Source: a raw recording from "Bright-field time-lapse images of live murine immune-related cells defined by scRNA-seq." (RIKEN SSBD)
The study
The depositors filmed single live mouse cells in bright field, then isolated each with an automated cell picker and profiled it by single-cell RNA sequencing, which gave its type. One set covers three cell lines (T cell, leukemia, hematopoietic progenitor); the other, which includes this movie, covers primary peripheral blood mononuclear cells (CD4+ T, CD8+ T and B cells).

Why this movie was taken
It is one of many recordings pairing a cell's appearance over time with its sequenced type; it was not chosen for a particular event. It shows one primary CD4+ T cell. Greyscale transmitted light, Nikon Ti2-E inverted microscope, 20x objective, one focal plane; there is no reporter, and brightness is optical contrast that depends on focus. 30 frames, 1 min apart, 0 to 29 min. The field is a 32 x 32 µm crop, enlarged 4x (0.08 µm per pixel as shown; original 0.32 µm), with fixed contrast and no frames dropped or averaged. The crop appears to be re-centred on the cell, so travel cannot be read. Any other cell in view is of unknown type. No treatment or control is recorded; strain, medium, temperature and substrate are not given.

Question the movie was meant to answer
What do the shape, outline and internal contrast of a CD4+ T cell look like over 29 min, and do they change?

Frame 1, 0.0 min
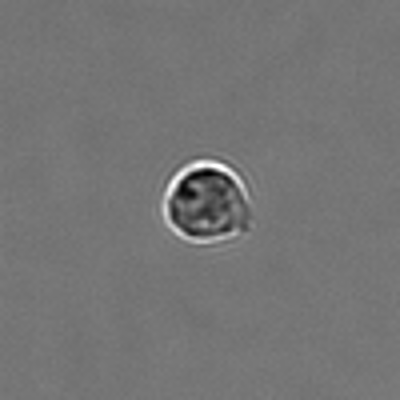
This CD4+ T cell is a small circulating helper lymphocyte, and it looks mostly rounded but asymmetric on one side. In such cells a large nucleus packed with condensed chromatin nearly fills the body, leaving a thin rim of cytoplasm with a few mitochondria and the centrosome. Beneath the membrane lies a cortex of actin and myosin. Local actin polymerisation can push out a thin front, while myosin contraction gathers a rear uropod. In other work, unstimulated human blood T cells were already very round, and chemokine set up a front-rear axis within a few minutes [PMC12457651]. The movie asks how much of that remodelling a single unstimulated-looking cell performs over half an hour, before its type is read from RNA.

Here the cell measures about 6–7 µm across, as expected for a resting lymphocyte rather than an enlarged blast. Its strongly refracting border suggests an intact membrane and a thick, rounded body. That border breaks at one corner, where the cell tapers into a small, low-contrast point, probably a thin protrusion or a short uropod; one frame cannot say which. The mottled interior probably combines chromatin clumps with overlying organelles, and the darkest patch near the opposite edge cannot be identified without a label.

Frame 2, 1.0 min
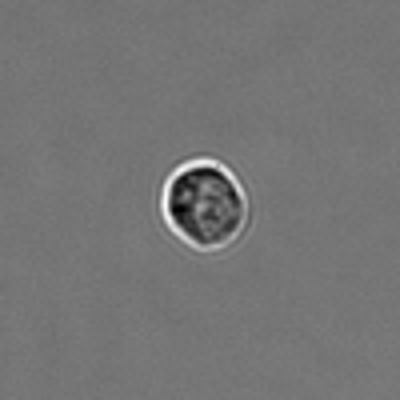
The CD4+ T cell is remodelling its surface within a single minute. The thin, low-contrast point at its corner is gone, and a continuous refracting border now closes that side. This favours a short-lived protrusion over a stable uropod: its actin probably disassembled while cortical actomyosin tension drew the membrane back. The cell is not a perfect sphere, because it has lengthened slightly and now tapers to a blunt end about a sixth of a turn from the old point, so the cortex is probably still uneven.

The interior has also rearranged. The darkest patch now lies farther along the same margin, beside a new bright spot, if it is the same structure. A loosely attached cell could simply have rolled, hiding the protrusion above or below the focal plane. A rigid turn in the plane of view fits poorly, since the patch and the taper would have shifted in opposite directions. Tilting combined with real shape change remains plausible.

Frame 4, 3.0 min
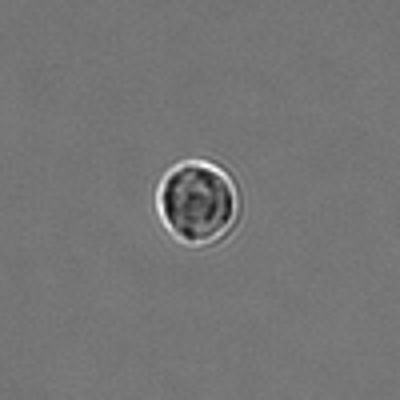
The CD4+ T cell pulls itself into a nearly round shape, then relaxes into a slightly egg-shaped one. The blunt taper is largely gone by 2 min, leaving an almost circular outline about 7 µm across. By 3 min one end narrows weakly again, near the earlier taper. Cortical actomyosin tension probably smooths the surface, while small local differences in cortex or contents keep it from staying perfectly round. No protrusion extends in the focal plane, so nothing here shows sustained polarisation or crawling.

The interior changes more than the outline. The dark margin, concentrated on one side at 2 min, gives way to separate patches on opposite sides, a compact spot at the narrow end and curved bands nearer the centre. These bands could be chromatin or the nuclear edge, though diffraction in this small round cell could add rings. Rolling or tilting, which the more even refracting border would also fit, explains this more simply than rapid rebuilding of the nucleus. Organelle movement may contribute.

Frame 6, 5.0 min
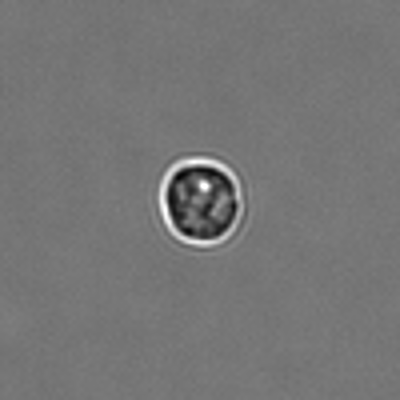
The CD4+ T cell stays compact and rounded while its contents or orientation keep shifting. It loses its narrow end by 4 min, with only a slight shoulder in the border, and by 5 min it is a blunt, rounded body with a small notch on one flank. Cortical tension could keep it compact, but roundness alone does not prove active contraction: in other work, T lymphoblasts with disrupted actin, or with myosin II inhibited under chemokine, also became spherical [PMC3131241]. No sustained front or uropod shows in the focal plane.

Inside, the compact spot at the old narrow end disappears, a dark patch shows off-centre at 4 min, and a small, sharp bright spot appears by 5 min. This could be a refractile vesicle or lipid droplet, or a surface bump or protrusion seen end-on, focusing light like a lens. Whether it is the bright spot seen at 1 min is unknown. The halo and dark margin also thicken, so a change in height or tilt probably contributes, and the slightly larger outline is not good evidence of swelling.

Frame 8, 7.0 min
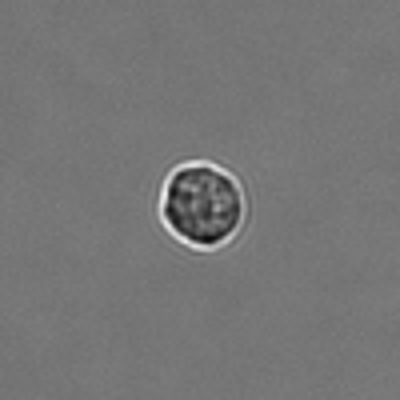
The CD4+ T cell goes from smooth and rounded to faintly angular, so its cortex is still being reshaped at nearly constant overall size (about 7 µm). At 6 min the outline is almost circular, but the refracting border thins and breaks on the flank that carried the notch at 5 min. A small fold or thin protrusion could do this. However, that side has had the faintest border in every frame so far, whatever the cell's shape, so an optical bias probably contributes and the recurrence is weak evidence for a lasting local feature. By 7 min the border there is closed again, while blunt corners have formed elsewhere, with a shallow dip between two of them. Patchy actomyosin tension or low ruffles would probably produce this; none of the corners grows into a front or uropod.

The sharp bright spot is gone by 6 min, leaving only a dimmer, broader patch nearby, so it was either a brief surface bump or a granule that left focus. The interior then looks finer and lower in contrast, with a dark patch at one blunt corner. Tilting or a change in height explains this more readily than chromatin reorganisation.

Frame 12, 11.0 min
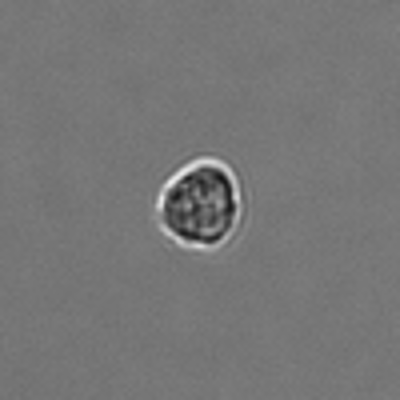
The CD4+ T cell now deforms more strongly, and a small, weakly refracting surface feature keeps reappearing at different places on its edge. The cell is nearly circular at 8 min, with a bright wedge interrupting its dark margin. By 9 min it is egg-shaped, with a tiny tuft breaking through the border beside the narrower side. At 10 min it comes to a blunt point with a broken border, and at 11 min the point and gap lie on roughly the opposite side, between flattened flanks. The features at 9 and 11 min are the surest, because they lie away from the side where the border has usually been faintest.

Local actin protrusion against a contractile cortex could produce this, either as successive short-lived blebs or ruffles or as one small protrusion carried around as the cell rolls. The earlier preference for a short-lived protrusion over a stable uropod now looks less secure, because a lasting one could turn in and out of focus. One-minute sampling cannot separate these. The interior pattern also changes every minute, which fits rolling, but the flattened flanks suggest that the cell body deforms too. No broad front persists.

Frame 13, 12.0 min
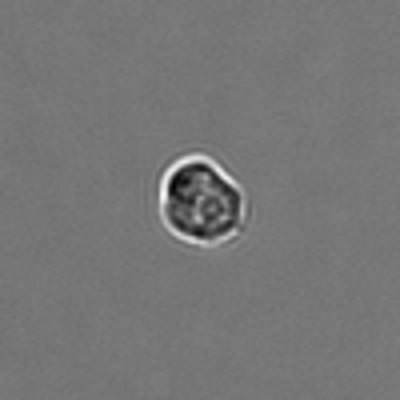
The CD4+ T cell relaxes one side and flattens another within a minute, so its cortex is deforming rather than just being carried around in the plane. The flank that was flat at 11 min, next to the gap, is now rounded. A different flank has become straight to slightly concave, ending in a blunt corner, and the refracting border now breaks beyond that corner, about a third of a turn from the earlier gap. The outline closely resembles that of 10 min, when the same flank was straight, so the cell may be rocking, or contracting repeatedly, between two shapes. A dark patch stays near the same margin. If it is the same structure, a rigid turn in the plane cannot have carried the gap across, so a new local protrusion or ruffle, or one tilting into focus, fits better; the gap also lies on the usually faint side, so part of it may be optical. Local actomyosin contraction could flatten the flank, with cell size unchanged at about 7 µm.

Inside, a ring about 1.5–2 µm wide with a brighter centre now stands out. It could be chromatin around a nucleolus, a vesicle, or a diffraction ring around a small granule; only persistence would help to separate these.

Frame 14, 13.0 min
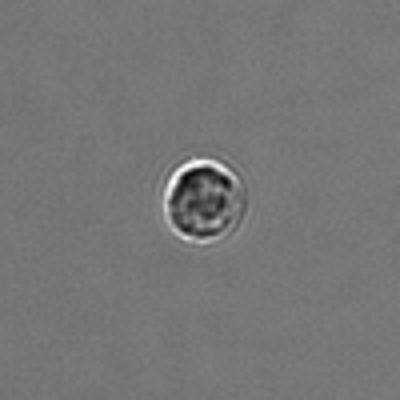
The CD4+ T cell rounds up over most of its surface, while one side becomes thin and nearly free of contrast. The flank that was flat or slightly concave at 12 min bulges back out, so any cortical contraction there has probably eased. Next to it, between the blunt corner and the 12-min gap, the strong refracting border and dark margin give way to a pale crescent about 1 µm wide, bounded by a faint outer edge. The cell's projected area falls by roughly a tenth as its border weakens overall, so a change in height or tilt probably contributes; loss of volume is not a safe inference.

This is the broadest weak zone so far, and it could be a low actin-rich lamella or a shallow bleb of organelle-poor cytoplasm. Because it adjoins the last gap, that gap may have been its beginning. But it also occupies the side whose border has been faintest in most frames, so a modest tilt could erase the border there; only persistence or outward growth would make the crescent a true front.

The ring inside no longer stands out, and irregular dark patches occupy the centre, so it gives no support for a stable nuclear structure.

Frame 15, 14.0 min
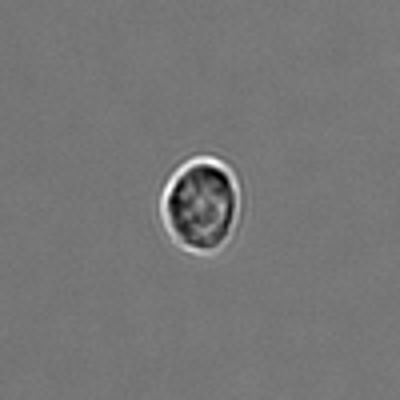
The CD4+ T cell closes its pale side and stretches into an oval, about 8 by 6.5 µm including the refracting border, up from about 6.9 by 6.3 µm a minute earlier. A continuous border and dark margin now close the flank that held the crescent, and the long axis runs roughly along that flank instead of out through it. The crescent therefore did not mature into a leading front; it was probably a short-lived lamella or bleb drawn back by the cortex, or a side that tilted back into focus.

The cell gains about a micrometre in length without narrowing, and its projected area rises by more than a tenth, so squeezing by the flanks cannot be the whole explanation. An elongated cell tipping from partly end-on to lying flat, or a cell settling and spreading slightly, fits both dimensions better; swelling on this timescale is unlikely but cannot be tested. The end with the slightly weaker border is blunt, so nothing yet marks a front or uropod. A pale arc around a grey central patch resembles one on the same side at 13 min and may follow the nuclear edge, but the rest of the interior has changed.

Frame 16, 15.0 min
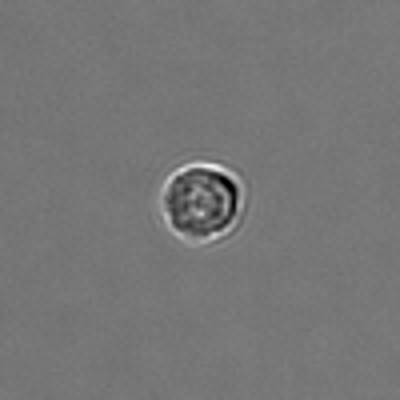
The CD4+ T cell gives up its oval shape within a minute and returns to a nearly round body, with one small, weakly refracting point. Its length falls from about 8 to 7 µm while its width stays near 6.5 µm, so its projected area shrinks by about a tenth. Relaxing flank contraction alone should have widened the cell, unless it became taller. An elongated cell tipping towards end-on would explain both dimensions, and this strengthens the case for rolling or tilting. The border also weakens all round, so a change in height relative to the focal plane could account for part of the shrinkage; real loss of volume is unlikely but cannot be tested in one focal plane.

The point breaks the border near the end where it was already weaker at 14 min, so a small protrusion may be emerging or turning into view there. The dark margin still lies on the same flank, now concentrated into a thick crescent, which argues against a large in-plane turn. The pale arc inside that flank also recurs but now runs more parallel to the border, so it could be the nuclear edge or a diffraction ring. A central bright spot is new.

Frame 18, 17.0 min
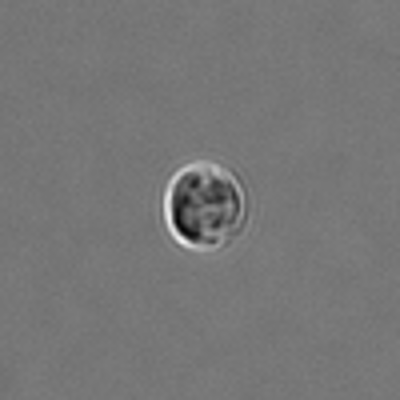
The CD4+ T cell becomes strongly lopsided, then draws its thin side back in, leaving an indentation. By 16 min the dark margin has moved to the opposite flank and the 15-min point is gone, while the other side is a pale, streaked zone with a faint outer edge and a shallow dip marks the border beside the dark flank. A whole flank switching sides within a minute fits rolling or tilting better than the rebuilding of nucleus and cytoplasm.

By 17 min the dark flank has stayed roughly in place, so the cell need not have turned far again. The pale zone has narrowed and regained a thin border, except at a small cleft where the edge hooks inward. This could be a lamella or bleb being retracted, with cortical contraction folding the membrane, or a ruffle overlapping the body. The zone lies on the usually faint side, so its paleness alone is weak evidence of activity. A second pale cap has appeared at one end, well away from that side, and the cell lengthens to about 7.3 by 6.4 µm. The cap is therefore the better sign that the changes are not confined to one side, and nothing has settled into a front.

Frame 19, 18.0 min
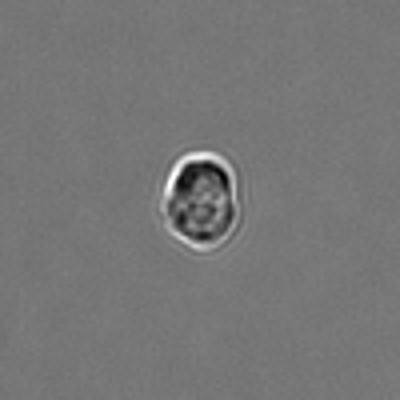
The CD4+ T cell stretches along the long axis it already had, to about 7.9 by 6.4 µm, and becomes two-part in outline. It gains about 0.6 µm in length while its width falls by 0.2 µm at most, so its projected area rises by 6–9%. Contraction around the flanks could contribute, but squeezing at constant height would not enlarge the projection, so some flattening or tilting into the plane is likely too. Slight shoulders on both flanks separate a strongly refracting, dark-rimmed dome from a weaker-edged half that narrows to a blunt end. A shallow actomyosin constriction could make this waist, as in some crawling lymphocytes, but two parts lying at different heights would look similar.

The former pale cap has become the dark, thick-edged dome, and the cleft has closed, so neither marked a lasting front. Because the dark margin moved from flank to end without the long axis turning, in-plane rotation alone cannot explain the change. A roughly 2 µm ring in the weaker half resembles the one at 12 min, but its identity remains uncertain.

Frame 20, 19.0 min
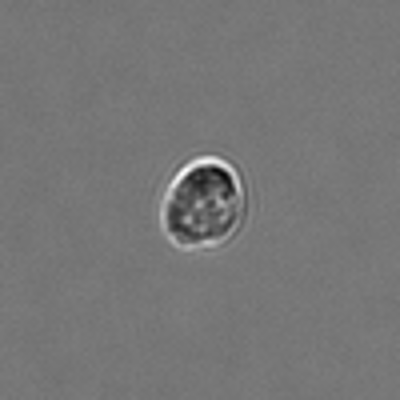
The CD4+ T cell keeps its two-part organisation for another minute but loses its waist. The strongly refracting, dark-rimmed dome stays at the same end while the long axis swings by about 30 degrees, and the weaker-edged half fills out as the shoulders smooth. Length, greatest width and projected area barely change, at nearly 8 by 6.4 µm. A constriction around the flanks may therefore have relaxed and been replaced by a smoother oval, or the cell may have turned a little, hiding the waist; neither flattening nor swelling is needed.

At the end opposite the dome, the blunt tip becomes a low rounded lobe beside a shallow indentation. This could be a small bleb or the start of a uropod, with local cortical tension drawing in the membrane next to it. One frame cannot establish lasting polarity. The 2 µm ring gives way to scattered bright and dark spots, so it again looks more like a transient optical pattern, or a structure leaving focus, than a stable nuclear feature.

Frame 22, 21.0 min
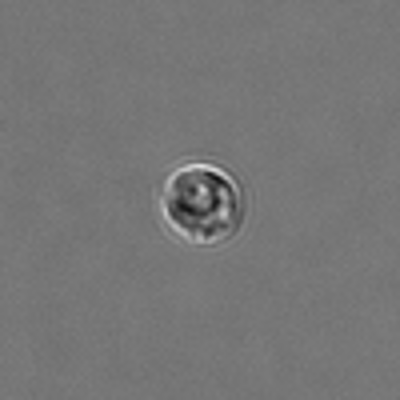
The CD4+ T cell abandons its two-part organisation and rounds up in two steps. By 20 min the low lobe and neighbouring indentation are gone, leaving a shorter body, about 7.3 µm long, with a slight flank shoulder and a blunt corner. The lobe was therefore more likely a brief bleb than a lasting uropod, unless it tilted out of view. The dome and its dark margin persist at the same end, so some front-to-back asymmetry outlasts the lobe.

By 21 min that asymmetry has largely faded and the cell is nearly circular, about 6.5 µm across. Over the two steps its length falls by over a micrometre without compensating widening, so, as at 15 min, it has probably become taller or tipped end-on. The whole border is also fainter than in any earlier frame, which points to a change in height or focus as part of the cause, and its weak points on one flank and at the end opposite the former dome may partly reflect that.

Inside, a dark arc about 3.5 µm across now encloses a paler centre, with bright patches outside it. It is broader than the earlier rings and could mark the nuclear edge with organelles beside it, but diffraction remains possible.

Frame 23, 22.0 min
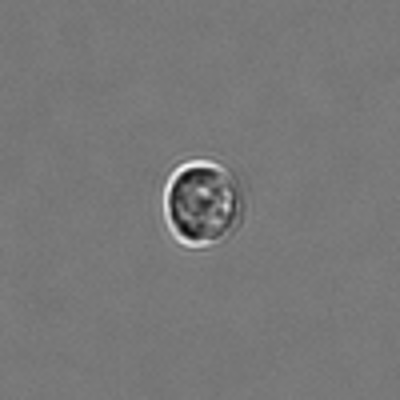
The CD4+ T cell leaves its round state and becomes a smooth oval, lengthening from about 6.6 to 7.1 µm while narrowing only slightly. Its projected area is the same or a few per cent larger, depending on where the faint flank's edge is drawn. Mild cortical contraction across the flanks could squeeze it lengthwise, but a tilted or slightly flattened cell would look similar and fits at least as well. The left-over weak points on the far flank and at the end opposite the former dome have closed, and neither grew into a protrusion.

One flank and both ends now have a thick refracting border and dark margin, while the opposite flank has a thin edge. The dark margin has thus switched sides, as it did at 16 min. The thin flank, however, is the side whose border has been faintest in nearly every frame, so its thinness is probably partly optical. A bright spot near the centre and bright patches beside the thin flank stay in similar places. If these are the same structures, a modest tilt or uneven change in height fits better than a large roll. The 3.5 µm arc has broken up around a dark central patch, which weakens its reading as a nuclear edge.

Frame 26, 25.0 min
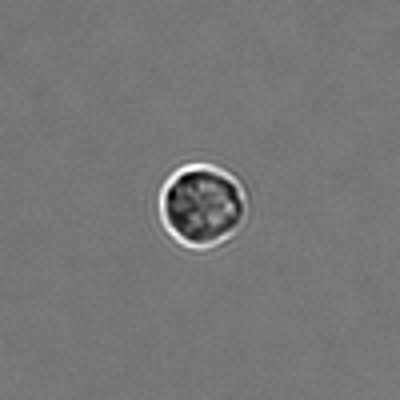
The CD4+ T cell pushes out its thin-edged flank and then closes a firm border over it. By 23 min that flank has become a blunt point with a break in the border, widening the cell from about 6 to nearly 7 µm with little loss of length. A brief bleb or actin-driven protrusion would probably do this; the border break falls on the usually faint side, but the displaced outline does not depend on it. By 24 min the break has closed and a weak, uneven border lies on the neighbouring shoulder. By 25 min a thick border encloses a nearly round body about 7 µm across, leaving a blunt corner near the former point, so the protrusion did not become a front.

The dark margin is strongest opposite that flank through 24 min, but by 25 min it runs almost all the way round. Bright patches recur inside the active flank, and the interior pattern shows no large in-plane turn. If these are the same structures, a large roll is unlikely, and local cortical deformation better explains this episode, though tilt is not excluded. The larger outline is not evidence of swelling: flattening, tilt or the thicker halo could each contribute. The finer interior still rearranges every minute without a stable nuclear edge.

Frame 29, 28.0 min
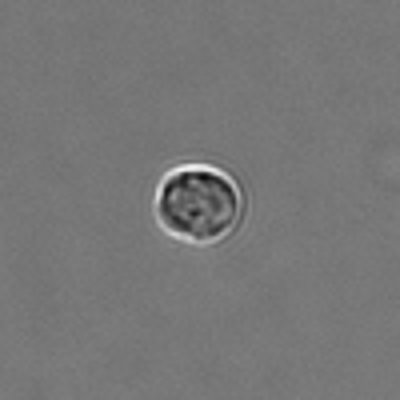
The CD4+ T cell loses its firm border on one flank again, then shows a brief protrusion elsewhere. By 26 min the refracting border and dark margin fade along the flank that closed at 25 min, while the body stays about 7 µm across. The outline does not push out there, and this is the side whose border is faintest in nearly every frame, so a slight tilt or change in height could explain the fading; renewed edge activity is possible but not shown.

By 27 min that flank has a thin, faint edge again, and a thin tuft, roughly 1 µm long, projects through a break about a quarter turn away. Its spiky shape suits a small actin ruffle or filopodium-like protrusion better than a smooth bleb. The body narrows to about 6.4 µm, then by 28 min becomes an oval of about 7.1 by 6.5 µm with its long axis turned across the former one. A thick border replaces the tuft, and a small notch appears on the opposite side. Retraction with shifting cortical tension could explain this, but rolling could also carry the tuft into and out of view. Still no front persists, and the interior keeps rearranging.

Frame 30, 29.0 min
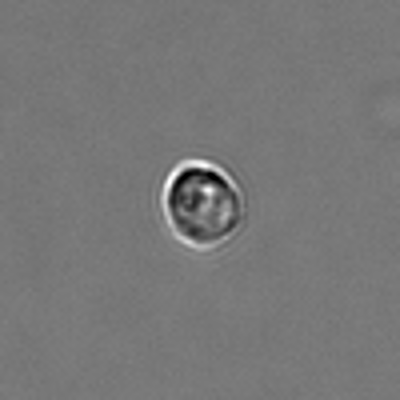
The CD4+ T cell ends the recording still reshaping, with its long axis switching across the body again. It goes from about 7.1 by 6.5 µm to 7.4 by 6.5 µm at nearly constant projected area. The thickest border and dark margin stay at roughly the same end, so a quarter-turn in the plane does not fit. Shifting actomyosin tension, with or without some tilting, is more likely. The 28-min notch has smoothed out, while one flank has straightened toward a blunt corner where the border almost fades, on the side where it is usually faintest. A compact bright spot has sharpened beside the dark margin; a granule or a surface bump focusing light could produce it.

Over 29 min, this cell stays a compact body of about 6–8 µm whose outline and internal contrast change from minute to minute. Short-lived points and tufts recur, but none becomes a lasting front or uropod. Pale zones recur too, but mostly on the one side where the border is faint in nearly every frame, so they are weaker evidence of edge activity. The cell therefore looks restless without demonstrable polarity, though rolling and true deformation cannot be fully separated, and re-centring hides any migration.

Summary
The CD4+ T cell is a small lymphocyte that stays compact, about 6–8 µm across, while its edge keeps changing; local actin growth and an uneven actomyosin cortex probably drive part of this, and rolling or tilting another part. A low-contrast point present at 0 min is gone by 1 min, and the cell then stays mostly rounded, becoming faintly angular by 7 min. From 9 to 12 min, small points and border gaps appear at different places and flanks flatten, with similar outlines at 10 and 12 min. A pale crescent at 13 min is closed off by 14 min, when the cell is oval; it is nearly round again at 15 min. It becomes lopsided at 16–17 min, stretches into two parts at 18–19 min and rounds up by 21 min. One flank then protrudes at 23 min, closes by 25 min and fades again at 26 min. A thin tuft shows at 27 min and is gone by 28 min. No front or uropod lasts, and the cell is still reshaping at 29 min.

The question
The movie answers this partly. This CD4+ T cell has a compact, rounded to oval body with a refracting border that is usually strong but often locally broken, and a mottled interior. All three features clearly change within minutes. The outline is tapered at 0 min, angular at 7 min, nearly round at 15 and 21 min, two-part at 18 min and egg-shaped at 29 min. The dark margin and inner arcs differ in almost every frame. Other cells of the dataset give some context. Three other CD4+ T cells also change outline from minute to minute by similar amounts, and one starts elongated with a tail-like end, then rounds up within about 6 min; a B cell that stays round changes its outline less. The interior of that B cell also changes every minute, so interior change alone does not show remodelling of the T cell. What remains unclear is the cause: one focal plane cannot fully separate deformation from rolling, tilting or height change, nor identify the nucleus or organelles. So few cells cannot show what is typical of CD4+ T cells.

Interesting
First, brief edge points and tufts recur without lasting polarity. The clearest are at 0, 9, 11, 23 and 27 min, where the outline is displaced or the break lies away from the usually faint side. The cell could be probing its surroundings, blebbing, or poorly attached. I am fairly sure these changes recur, but unsure of the mechanism. Faster imaging of labelled F-actin and membrane, with Arp2/3 or myosin inhibitors, would separate ruffles from blebs.

Second, the cell elongates and rounds up repeatedly, and its projected area does not stay constant: it falls by roughly a tenth at 13, 15 and 21 min and rises by more than a tenth at 14 min and by 6–9% at 18 min. The border tends to be stronger when the area is larger, so tipping, flattening or a change in height probably contributes each time, and flank contraction alone explains none of the large steps. My confidence is moderate that height or tilt matters, and low for how much. Three-dimensional imaging with a volume dye would test this.

Third, the border is faintest on the same side in 28 of 30 frames, including the pale zones at 13, 16–17, 22–23 and 26 min. This could look like a persistent polarity, but other cells filmed in this dataset, B cells included, each show their own fixed weaker side, so uneven optics is the simplest explanation. A real, weak axis underneath is not excluded; the dark margin, which moves around, does not follow it consistently. My confidence in the optical reading is moderate. Rotating the sample, or labelling the centrosome and myosin and then adding chemokine, would show whether a biological axis exists.

